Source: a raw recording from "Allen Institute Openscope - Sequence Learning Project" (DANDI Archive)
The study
Head-fixed mice on a running wheel passively watch three 2 s greyscale natural movie clips (A, B, C) while two-photon microscopy images four visual cortical areas at two depths each. Sessions in random order come before and after training with fixed A-B-C. The study asks whether cortical neurons come to predict a learned sequence, and whether this is common to several areas.

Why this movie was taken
One of many recordings, not chosen for its content; random-order block after 500 A-B-C repeats, no earlier training session on record, 61 min into the session. Awake male mouse 690567, Cux2-CreERT2;Camk2a-tTA;Ai93; anteromedial area (AM), 183 µm deep. GCaMP6f in upper-layer excitatory neurons brightens when a cell fires. Left: fluorescence. Right: dF/F against each pixel's clip median, 0 to +49%; speckle is noise. 142 frames, 0-59.32 s, about 0.42 s apart, each averaging 4 raw frames; 1.21 µm pixels; motion-corrected, smoothed. Consecutive 2 s stimuli from -1.2 s (G = grey): A B B C C B C G B A A B C A G G G C C G B C B G A B B C G G B (last onset 58.9 s). Running, cm/s per 3 s: 40 42 32 30 8 18 36 25 48 30 28 43 42 17 5 46 43 10 27 46.

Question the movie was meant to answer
Which cells change in brightness, when, and is there any relation to the clips, grey screen or running?

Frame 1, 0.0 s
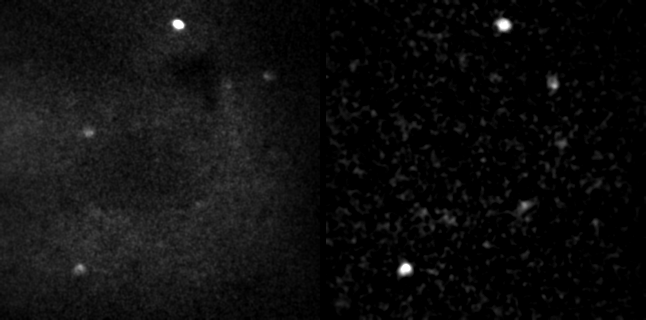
The tissue is layer 2/3 of area AM, a higher visual area, where excitatory pyramidal neurons combine input from primary visual cortex with feedback, thalamic and neuromodulatory signals. When one fires, calcium enters through voltage-gated channels and binds GCaMP6f. Brightness rises within tens to hundreds of milliseconds and decays over several hundred more, so each frame reports recent spiking rather than single spikes. In other work, upper-layer cells fire sparsely, and running alters their gain. The experiment asks whether 500 A-B-C repeats have left cells responding to clip identity, to order or to its violation, now that order is random.

At this moment the population is mostly quiet, with a few cells active about 1.2 s into clip A while the mouse runs fast (about 40 cm/s). Two widely separated somata, one near the top and one at lower left, stand far above their own medians. A cell beside the dark patch, probably a vessel's shadow, is weakly raised, and a fainter rise lower down is uncertain. The mid-left soma is visible in fluorescence but not in dF/F, so it sits near its usual level, perhaps with high resting calcium or indicator content. One frame cannot separate clip drive, running and spontaneous firing; repeats of A will help.

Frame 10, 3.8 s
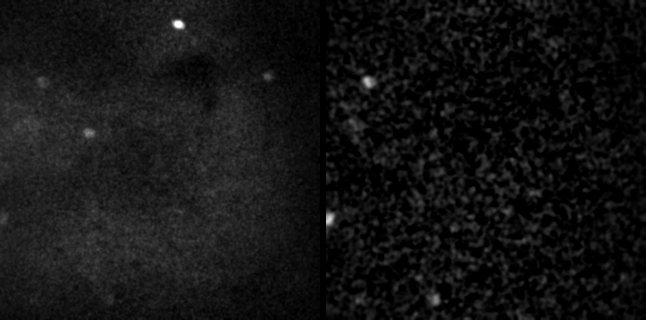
Activity passes to a different, still sparse set of pyramidal cells as clip A gives way to two showings of B (onsets at 0.8 and 2.8 s). The lower-left soma falls most of the way to its median by 0.8 s, as expected once spiking stops. The top soma subsides more slowly, until about 2.5 s, so it probably kept firing into B. It remains brightest in fluorescence, pointing to a high baseline from heavy indicator content or elevated resting calcium.

During the first B, a cell near the mid-left soma flashes at 1.3 s, probably a brief burst, and a bottom cell rises at 2.1 s, 1.3 s into the clip. An upper-left cell is strongly active by 2.5 s, still bright at 3.4 s and fading at 3.8 s, so its response spans the B–B boundary. A left-edge cell joins 0.6 s into the second B and brightens further.

Running stays near 40 cm/s, so speed alone does not explain the turnover. Clip content might: the bottom cell rises again by 3.8 s, 1.0 s into the second B, the first cell to repeat roughly its timing across both Bs. Two showings could still match by chance.

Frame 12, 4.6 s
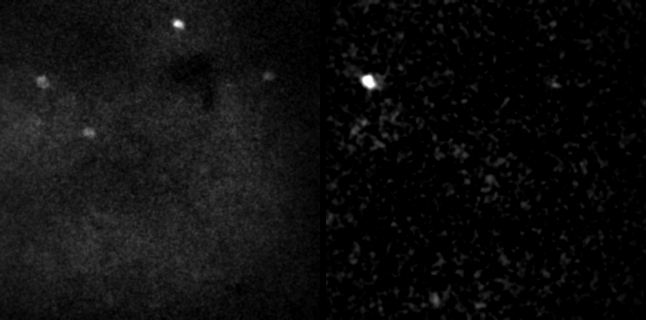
The late part of the second B recruits a short relay of cells, and one of them now looks clip-related. The upper-left pyramidal cell, falling back toward its median at 4.2 s, fires strongly again by 4.6 s, about 1.8 s into this B; its earlier activity began about 1.7 s into the first B. It repeats its timing, as expected if it responds to a late feature of B, although two showings could match by chance. Its rise comes just before C starts (4.8 s), so C cannot have caused it; anticipation is possible but untested.

At 4.2 s a central cell flares, two cells near the mid-left soma rise weakly, and the bottom cell peaks 1.4 s into this B, close to its 1.3 s timing in the first B, which suggests a mid-B preference. Most are nearly gone by 4.6 s, as is the left-edge cell, suggesting brief bursts. Slight focal movement during fast running could exaggerate this shared loss, since the top soma dims too.

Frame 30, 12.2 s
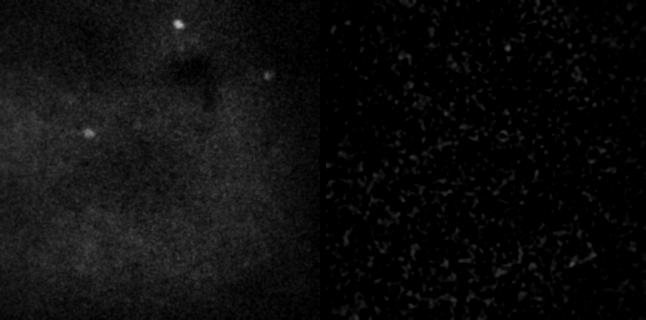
The upper-left pyramidal cell fires again at the end of the third B, which strengthens the idea that it responds to a late feature of this clip. Its calcium decays through the first C (a faint remnant at 5.9 s) and stays at its median through the second C. It is still silent 0.9 s into the new B, begins to rise at 10.5 s, before C, is strongly active by 10.9 s, and is back to its median at 12.2 s.

The spiking therefore began during B. The silence 0.4 s into the second C also argues against a response to any C onset. Because the cell responded when B was followed by B as well as by C, late-B tuning is simpler than prediction of C.

Other cells fire around it. A lower-right cell gives a brief, strong burst at 7.6 s, 0.8 s into the second C. The left-edge cell flares at 9.3 s, 0.5 s into B, and the bottom cell rises weakly at 10.1 s, again 1.3 s into B. The late-B response persists as running slows to about 30 cm/s, so it does not need the earlier 40 cm/s.

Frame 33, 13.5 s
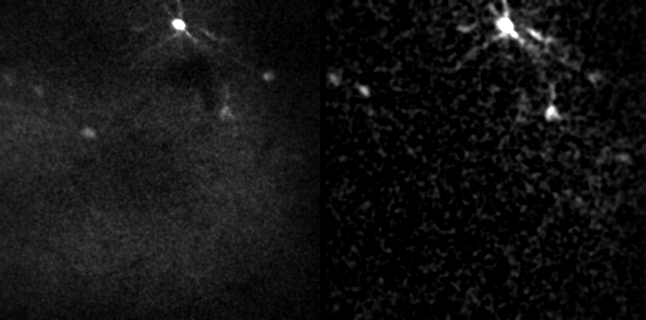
Several pyramidal cells fire almost together after clip C gives way to grey (12.8 s), the first near-synchronous event here. At 12.6 s the population is quiet. By 13.0 s a far upper-left cell and the cell beside the vessel shadow rise weakly, while the top soma brightens only to about its median. By 13.5 s these and a second upper-left cell are well above their medians, the top soma most strongly. Its branching dendrites light up, probably because back-propagating spikes, perhaps with synaptic input, open dendritic calcium channels. A process above the cell by the shadow also lights up; it could be that cell's own dendrite or a distant branch of the top cell.

Loss of the clip, or release from its suppression, could trigger this burst. However, running also falls from about 30 to 8 cm/s, so slowing or an arousal change fits too. Focus shift alone is unlikely, since the mid-left soma barely changes.

The late-B cell lies just beside the two active upper-left cells but stays silent, so its tuning is not broadened to grey onset. Later grey screens can help separate these causes.

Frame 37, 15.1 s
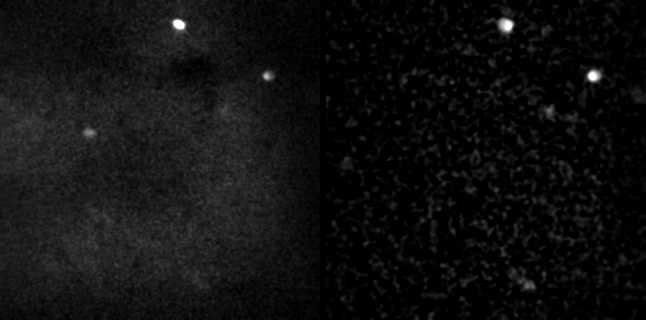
The burst during grey winds down cell by cell, but one more pyramidal cell joins late. The upper-right cell, only weakly raised at 13.5 s, is strongly active by 13.9 s, about 1.1 s after grey began. It stays bright through 14.3 s, then declines slowly, suggesting several spikes rather than one. The two upper-left cells and the cell by the vessel shadow have mostly faded by 14.3–14.7 s, so the event is a staggered recruitment, not a single synchronous volley.

The top cell's dendrites dim from 13.9 s and are largely gone by 14.7 s while its soma remains raised. Thin processes generally clear calcium faster because they have more membrane per volume, so spiking probably stopped or slowed.

All this precedes the next B (14.8 s), so B did not trigger it; grey and slow running remain confounded. By 15.1 s a bottom cell rises faintly, too weakly to assign to B. The upper-left cells are back near their medians, leaving a clean test for late-B tuning.

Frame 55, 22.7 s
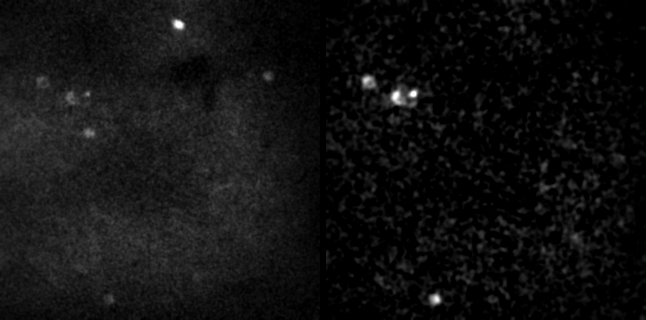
Clip-related firing becomes clearer for two groups of pyramidal cells. The late-B cell fires strongly at 16.8 s, 2.0 s into the fourth B and just as A begins, then clears by about 18 s. It had been silent at 16.4 s, so its onset is sharp. The fifth B ends with it again, more weakly, at 22.7 s, 1.9 s after onset and just before C. This time a ring-like soma nearby, as expected with indicator excluded from the nucleus, and a compact neighbour, perhaps a process or a clipped cell, are active as well. The bottom cell rises in the middle of both Bs, weakly at 16.0–16.4 s and strongly by 22.3 s.

Clip A also recruits the same cells twice. The upper cell by the vessel shadow, a lower-right cell and the lower-left soma are raised at 17.7 s, 0.9 s into the first A, and again at 19.8 s, 1.0 s into the second. All fade within about 0.4–0.8 s. They were also raised in the opening A, which supports a shared response to one moment of this clip. The top cell's dendrites brighten slightly at 21.5 s with little somatic rise.

Running rose from 18 to 36, then fell to 25 cm/s, so neither fast running nor the grey-period slowdown is required for either response.

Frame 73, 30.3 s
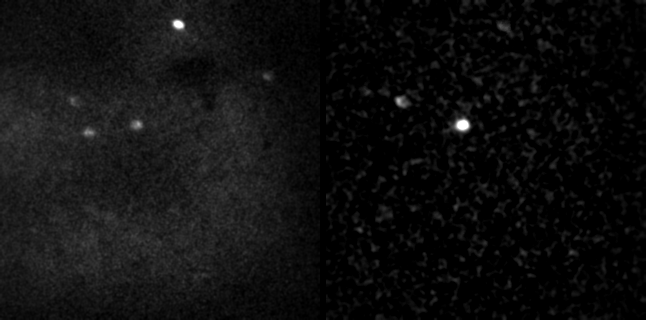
The top pyramidal cell repeats its strong grey-period response, which strengthens the case that losing the clip, or being released from it, drives this cell. It is silent 1.7 s into clip A (26.5 s), but by 27.3 s, 0.5 s into grey, its soma and dendrites are strongly loaded with calcium. The dendrites have cleared by 29.0 s and the soma is nearly back to its median by 30.3 s, so this is probably a burst near grey onset rather than sustained firing. Running is still about 30 cm/s, so the near-stop of the first grey is not required, although slowing from 48 cm/s could still contribute.

The two upper-left partners from the first grey join weakly at 27.3 s; the upper-right cell and the lower cell by the vessel shadow do not. Later in grey, a central cell rises from about 28.2 s and fires strongly by 30.3 s, with activity in the upper-left ring-like soma or an adjoining cell around 29.4–29.9 s.

Before grey, the late-B group decays through C, and a cell near the mid-left soma fires briefly around the C–A transition. At 25.7 s, 0.9 s into A, the upper cell by the vessel shadow fires again with the lower-left soma, as in the earlier As.

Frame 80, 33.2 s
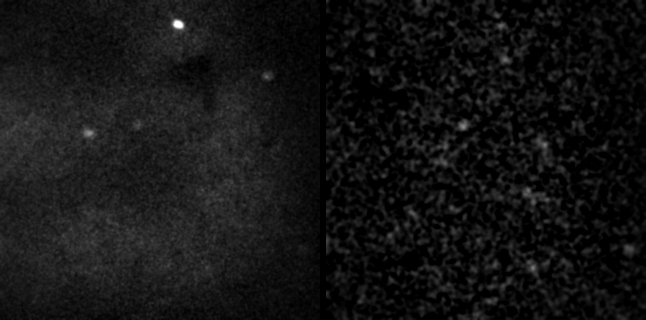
The top pyramidal cell fires again deep in unbroken grey, which weakens the earlier view that losing the clip drives it. It is near its median at 30.7 s. By 31.1 s, 4.3 s after the clips stopped, calcium fills its soma and branching dendrites, suggesting another burst with back-propagating spikes. The far upper-left cell, its partner at grey onset, joins at 31.1 s and peaks at 31.6 s, so the pair shares a drive that does not need a fresh clip loss. The dendrites have mostly cleared by 32.0 s, and the top soma fades through 32.8 s. Grey may simply permit recurrent spontaneous firing. The burst falls just after the third grey slot begins (30.8 s), so a 2 s stimulus rhythm continuing internally is possible, but the second slot (28.8 s) evoked none. Running averages 28 cm/s, much as before, so no sharp slowdown is evident, though 3 s averages could hide one.

A lower-right cell is briefly raised with the burst. The central cell's calcium decays and is gone by 32.0 s, then rises again at 32.8 s. This coincides with C onset, too early for C to have driven it, given visual delays. By 33.2 s, 0.4 s into C, only faint, scattered rises remain, so C evokes no clear early response.

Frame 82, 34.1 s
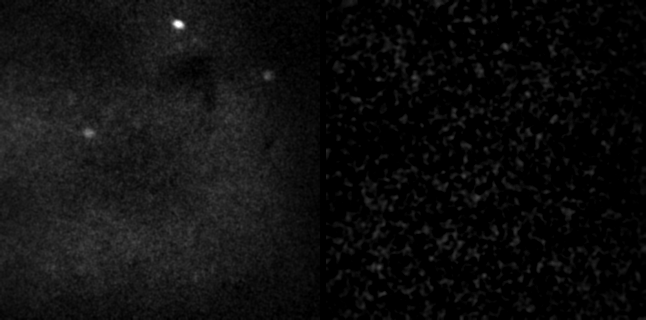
One pyramidal cell at lower right fires briefly about 0.9 s into clip C, while the rest of the sampled population falls almost silent. The cell is at most faint at 33.2 s, is strongly active in both fluorescence and dF/F at 33.7 s, and is back at its median by 34.1 s. So fast a loss suggests a single short burst, with calcium cleared as soon as spiking stopped. The slight darkening of the dF/F background is not lost activity: it is as large in the vessel shadow, so it is probably stray screen light.

The weak, scattered rises fade too: the central cell is nearly lost by 33.7–34.1 s and the right-edge cell by 34.1 s. The top cell is near its median, so its recurrent grey-period bursts have not continued into the first 1.3 s of C.

This same cell burst 0.8 s into an earlier C (7.6 s), so a feature of C could drive it. It was weak or silent in the other earlier Cs, however, so the drive would be unreliable; spontaneous firing or the increase in running (28 to 43 cm/s average) is not excluded. The next C begins at 34.8 s, so a repeat near 35.7 s would support clip tuning.

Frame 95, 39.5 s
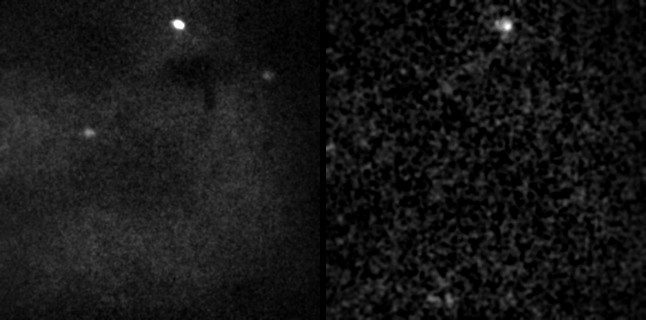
The top pyramidal cell fires strongly after yet another clip-to-grey change, which revives the idea that clip offset, or release from clip-driven suppression, drives it. It is at or below its median through the second C and 0.2 s into grey (37.0 s). By 37.4 s, 0.5 s after grey began, calcium fills its soma and proximal dendrites, suggesting a burst; earlier grey onsets gave similar delays. The far upper-left cell fires with it, as it did more weakly at the two earlier grey onsets, so a small group shares this drive. Running averages 42 cm/s, much as before, so slowing is not required, contrary to the alternative I kept open. The late burst in the long grey still shows that a fresh offset is not essential. The dendrites clear by 38.7 s and the soma decays into B, so B did not trigger this.

The lower-right cell is silent 1.0 s into the second C, weakening C tuning, and rises modestly at 37.0–37.4 s around grey onset instead. By 39.5 s, bottom cells rise faintly 0.7 s into B. The broad background rise is as large in the vessel shadow and at the dark edge as in tissue, so it is probably stray screen light from B rather than neuropil activity.

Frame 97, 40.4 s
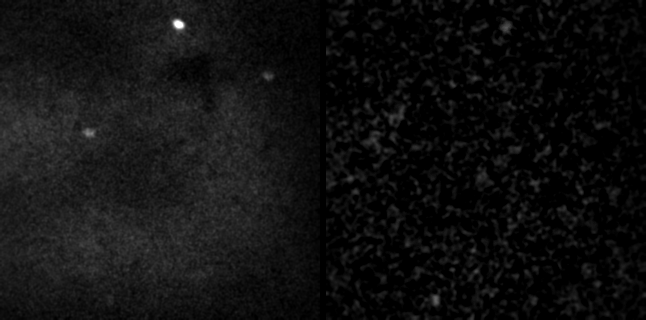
The top pyramidal cell finishes clearing calcium from its grey-period burst, while the bottom cell stays active through the middle of clip B. The top soma decays smoothly from 39.5 s to just above its median at 40.4 s, with no sign of renewed firing during B. At 40.4 s, 1.6 s into B, the late-B cell is still near its median. Its response usually emerged 1.7–2.1 s into earlier showings, so its absence here is not yet a failure. Faint patches elsewhere in the upper left are barely above the speckle.

The bottom cell stays modestly raised from 39.5 s, while its neighbour fades by 40.4 s. The same cell rose about 1.0–1.9 s into all five earlier Bs, so a preference for the middle of B is now likely, although its strength varies several-fold.

The broad background rise has reversed, so it was transient. It fell about as much in the vessel shadow as in tissue, so it probably follows the clip's screen light and says little about neuropil activity, running or focus.

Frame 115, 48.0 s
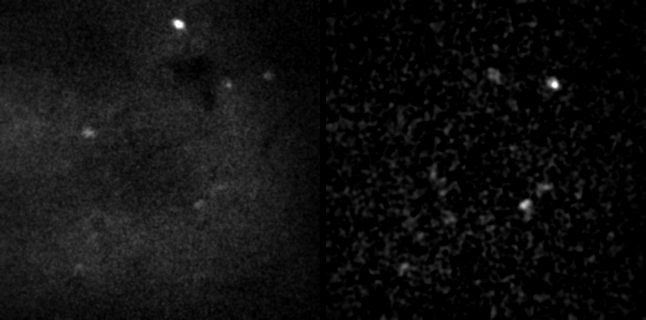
The top pyramidal cell fires after the fourth clip-to-grey change (44.9 s), strengthening the link with clip loss. It sits near or below its median 1.4 s into B, but by 45.4 s calcium fills its soma and branching dendrites; the dendrites mostly clear by 46.7 s. Running now rises (5 to 46 cm/s average), so slowing cannot be the common cause, though arousal may contribute. The far upper-left cell fires with it.

The late-B cell keeps its timing: it peaks weakly at 40.8 s, at the end of the preceding B, and strongly at 44.6–45.0 s, before and just at the switch to grey, so it is not driven by grey. The strong response comes with the mouse nearly stationary, so running is not required. The bottom cell again rises mid-B, strongest at 44.2 s, and was quiet in C between, supporting a B preference.

By 47.5–48.0 s, 0.6–1.2 s into A, the upper cell by the vessel shadow is strongly active with a lower-right cell and the lower-left soma. The shadow cell has fired about 1 s into all five As, and its two partners were raised each time in varying strength, so a response to a feature of A is now likely.

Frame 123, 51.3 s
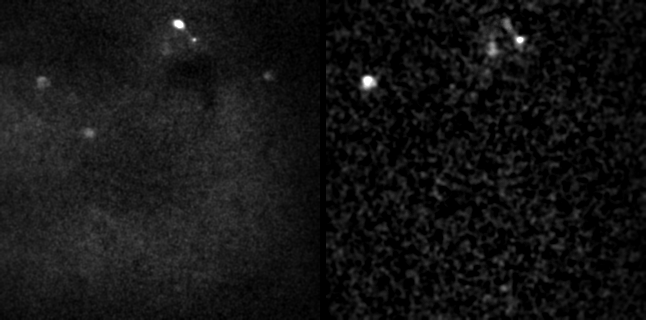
The late phase of B recruits the upper-left late-B pyramidal cell again, strengthening the case that it responds to a late feature of this clip. It is at its median 1.3 s into B (50.1 s), begins to rise by 50.5 s, is strongly active by 50.9 s and stays bright at 51.3 s. The repeat B had only just begun at 50.9 s, so it did not trigger this. The bottom cell is raised at 50.1–50.5 s, supporting its mid-B preference.

The top pyramidal cell fires 0.4 s or less into B, its soma and dendrites loaded at 49.2 s and the dendrites mostly cleared by 49.6 s. It came from A, and the far upper-left cell does not join, so the top cell's link with grey is not exclusive; it may answer some transitions or fire spontaneously. At 50.9–51.3 s a compact spot beside it brightens with little somatic rise: perhaps local dendritic calcium, or another cell's process. A cell between the top soma and the vessel shadow also begins to rise by 51.3 s.

The cells active during A are nearly gone by 48.4 s. The shadow cell lost its signal as quickly after an earlier A, so a short burst followed by ordinary indicator decay explains this.

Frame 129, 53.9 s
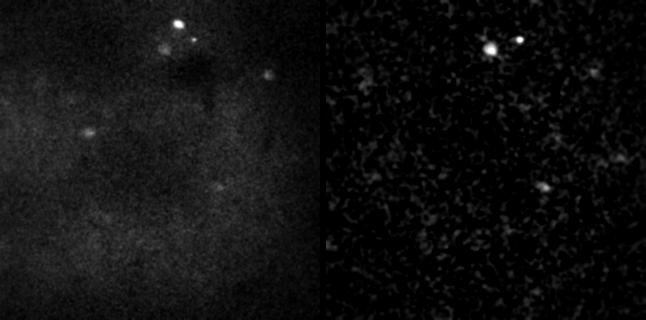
The late phase of B recruits the upper-left late-B cell again, the second time in this B–B pair, so the response recurs within about 2 s. Calcium from the previous event is almost gone by 52.2 s, then rises strongly at 52.6 s, 1.8 s into B and just before C (52.9 s), and is nearly cleared by 53.9 s. A second lobe appears by 53.0–53.4 s, probably an adjacent cell. Running averages only 10 cm/s, down from 43, so slow running alone does not explain the weak responses in two earlier Bs.

A lower-right cell starts faintly before C and peaks around 53.0–53.4 s. The cell between the top soma and the vessel shadow, already raised since 51.3 s, strengthens at 53.0 s and stays bright to 53.9 s. It therefore began firing during B and continued into C, which cannot have started it.

The compact spot near the top soma dips at 52.2 s and recovers while that soma stays near its median. It partly follows the cell between soma and shadow, favouring another cell's process over the top cell's dendrite. The bottom cell rises weakly mid-B, supporting its B preference.

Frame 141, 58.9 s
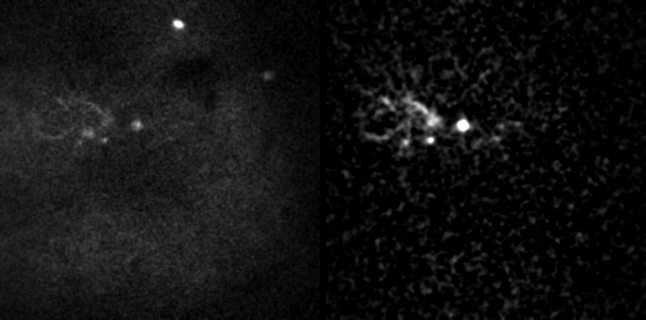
The top pyramidal cell has now fired after all five clip-to-grey changes, one of the movie's most consistent stimulus links. It is quiet late in C (54.7 s), but 0.7 s into grey (55.5 s) calcium fills its soma and long dendrites. The dendrites mostly clear by 56.4 s and the soma by 58.1 s. Running rises from 10 to 27 cm/s, so slowing is not required. The far upper-left cell gives its strongest response with it and has also risen at all five grey onsets. A second upper-left cell and a lower-right cell join briefly, while the cell between the top soma and the vessel shadow winds down.

As this burst decays, the central cell that fired late in the earlier long grey starts again at 56.4 s, peaks at 56.8 s, dips, then brightens further at 58.5 s, suggesting repeated bursts deep in grey. At 58.9 s branching dendrites around the mid-left soma light up while that soma changes little. They may belong to a cell outside the focal plane; the active central cell is less likely, since its earlier peak lit none. B begins only at 58.9 s, too late to drive this; spontaneous firing, or running's rise to 46 cm/s, could.

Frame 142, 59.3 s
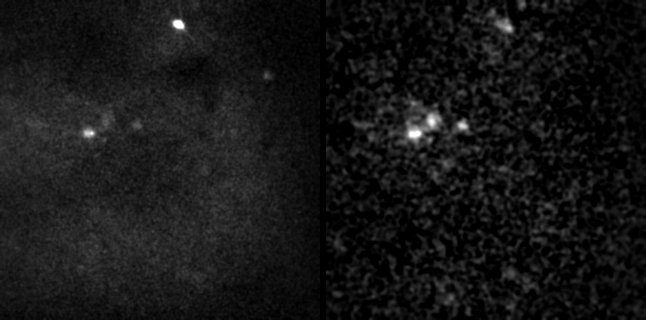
Calcium now stands high in the mid-left soma and in a cell just up and to its right, while the branching dendrites lit at 58.9 s have gone. The dendrites curved into that second cell's position, and the mid-left soma, near its median at 58.9 s, is now the strongest signal. This revises my suggestion that they came from an unseen out-of-plane cell: either of these two could be the parent. Thin dendrites may have loaded and cleared sooner than the soma, as expected from their small volume, or a brief focal shift during fast running (46 cm/s) may have exposed them. The recovering dF/F background does not help decide, because it rises in the vessel shadow too and probably reflects screen light from B. A true somatic burst is likely, but the timing of spiking is uncertain.

The repeatedly bursting central cell fades, so its grey-period firing is probably ending.

The top pyramidal cell rises modestly, with a thin process visible in fluorescence, about 0.4 s into B. A similar rise came early in an A–B transition, but the B after the previous grey evoked none, so B onset is not a reliable drive. The recording stops before late-B tuning can be tested again.

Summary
This patch of layer 2/3 in AM is mostly silent, with a few pyramidal cells at a time firing brief bursts that GCaMP6f reports with a lag.
- Grey-onset group: After each of the five changes from clip to grey, calcium filled the top cell's soma and dendrites, and a far upper-left cell rose with it (13.5, 27.3, 37.4, 45.4, 55.5 s). Both also fired deep in grey (31.1–31.6 s); the top cell alone fired at an A–B change (49.2 s).
- Late-B cell (upper left): It was active at the end of all nine completed Bs (2.9, 5.0, 10.9, 16.8, 22.7, 40.8, 45.0, 50.9, 52.6 s), weakly at 22.7 and 40.8 s. Two neighbours joined only at 22.7 s.
- Mid-B cell (bottom): It rose about 1.0–1.9 s into all nine, in varying strength.
- Clip-A group: The upper cell by the vessel shadow fired about 1 s into all five As (0.0, 17.7, 19.8, 25.7, 48.0 s), with a lower-right cell and the lower-left soma.
- Central cell: It fired deep in the two long greys (30.3 s; 56.4–58.9 s).

The movie ended with the mid-left soma and a neighbour bright (59.3 s).

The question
Largely answered for single cells. Different cells mark different moments: grey onset (about 0.5–0.7 s later, five of five), mid-B and late B (nine of nine), and about 1 s into A (five of five). C had no consistent responder; one lower-right cell burst about 0.8–0.9 s into two of eight Cs (7.6, 33.7 s). Running explains none of these: late-B firing occurred from about 5 to 43 cm/s and the A response from 18 to 48, though 3 s averages could hide brief effects. In two later recordings of the same field in this mouse, the late-B cell again followed seven of seven and six of eight Bs, the latter with the mouse still. The slow whole-field brightening in early B and darkening late in A and C is as large in the vessel shadow as in tissue, so it is probably screen light, not population activity. Responses fit clip content; few repeats and no pre-exposure recording leave sequence learning and prediction untested.

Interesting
1. Each clip moment has its own sparse cells, with variable gain. The late-B cell keeps its timing while its peak varies about threefold. In V1, responses to repeated natural movies are likewise episodes stable in time but unstable in gain across weeks (PMC8397750). Confidence is high for timing, low for the clip feature responsible. Cropped or time-shifted clips would test this.

2. A small group is co-active during A. Three separated cells rise together in every A, in different proportions. This could be a recurring ensemble or shared clip tuning. Confidence is high for co-activity, low for coupling. Trial-shuffled correlations over many As, then optogenetic activation of one member, could separate these.

3. The grey-onset cells do not strictly need a clip offset. The top and far upper-left cells fired together 4.3 s into grey, so release from clip suppression or an internal drive may matter as much as offset. The top cell's dendrites usually light with its soma; back-propagating spikes may open dendritic calcium channels, and synaptic input could add. Confidence is moderate. Varying grey duration while tracking pupil and running would help. The central cell's preference for long grey rests on two episodes, and it was silent in both later recordings.

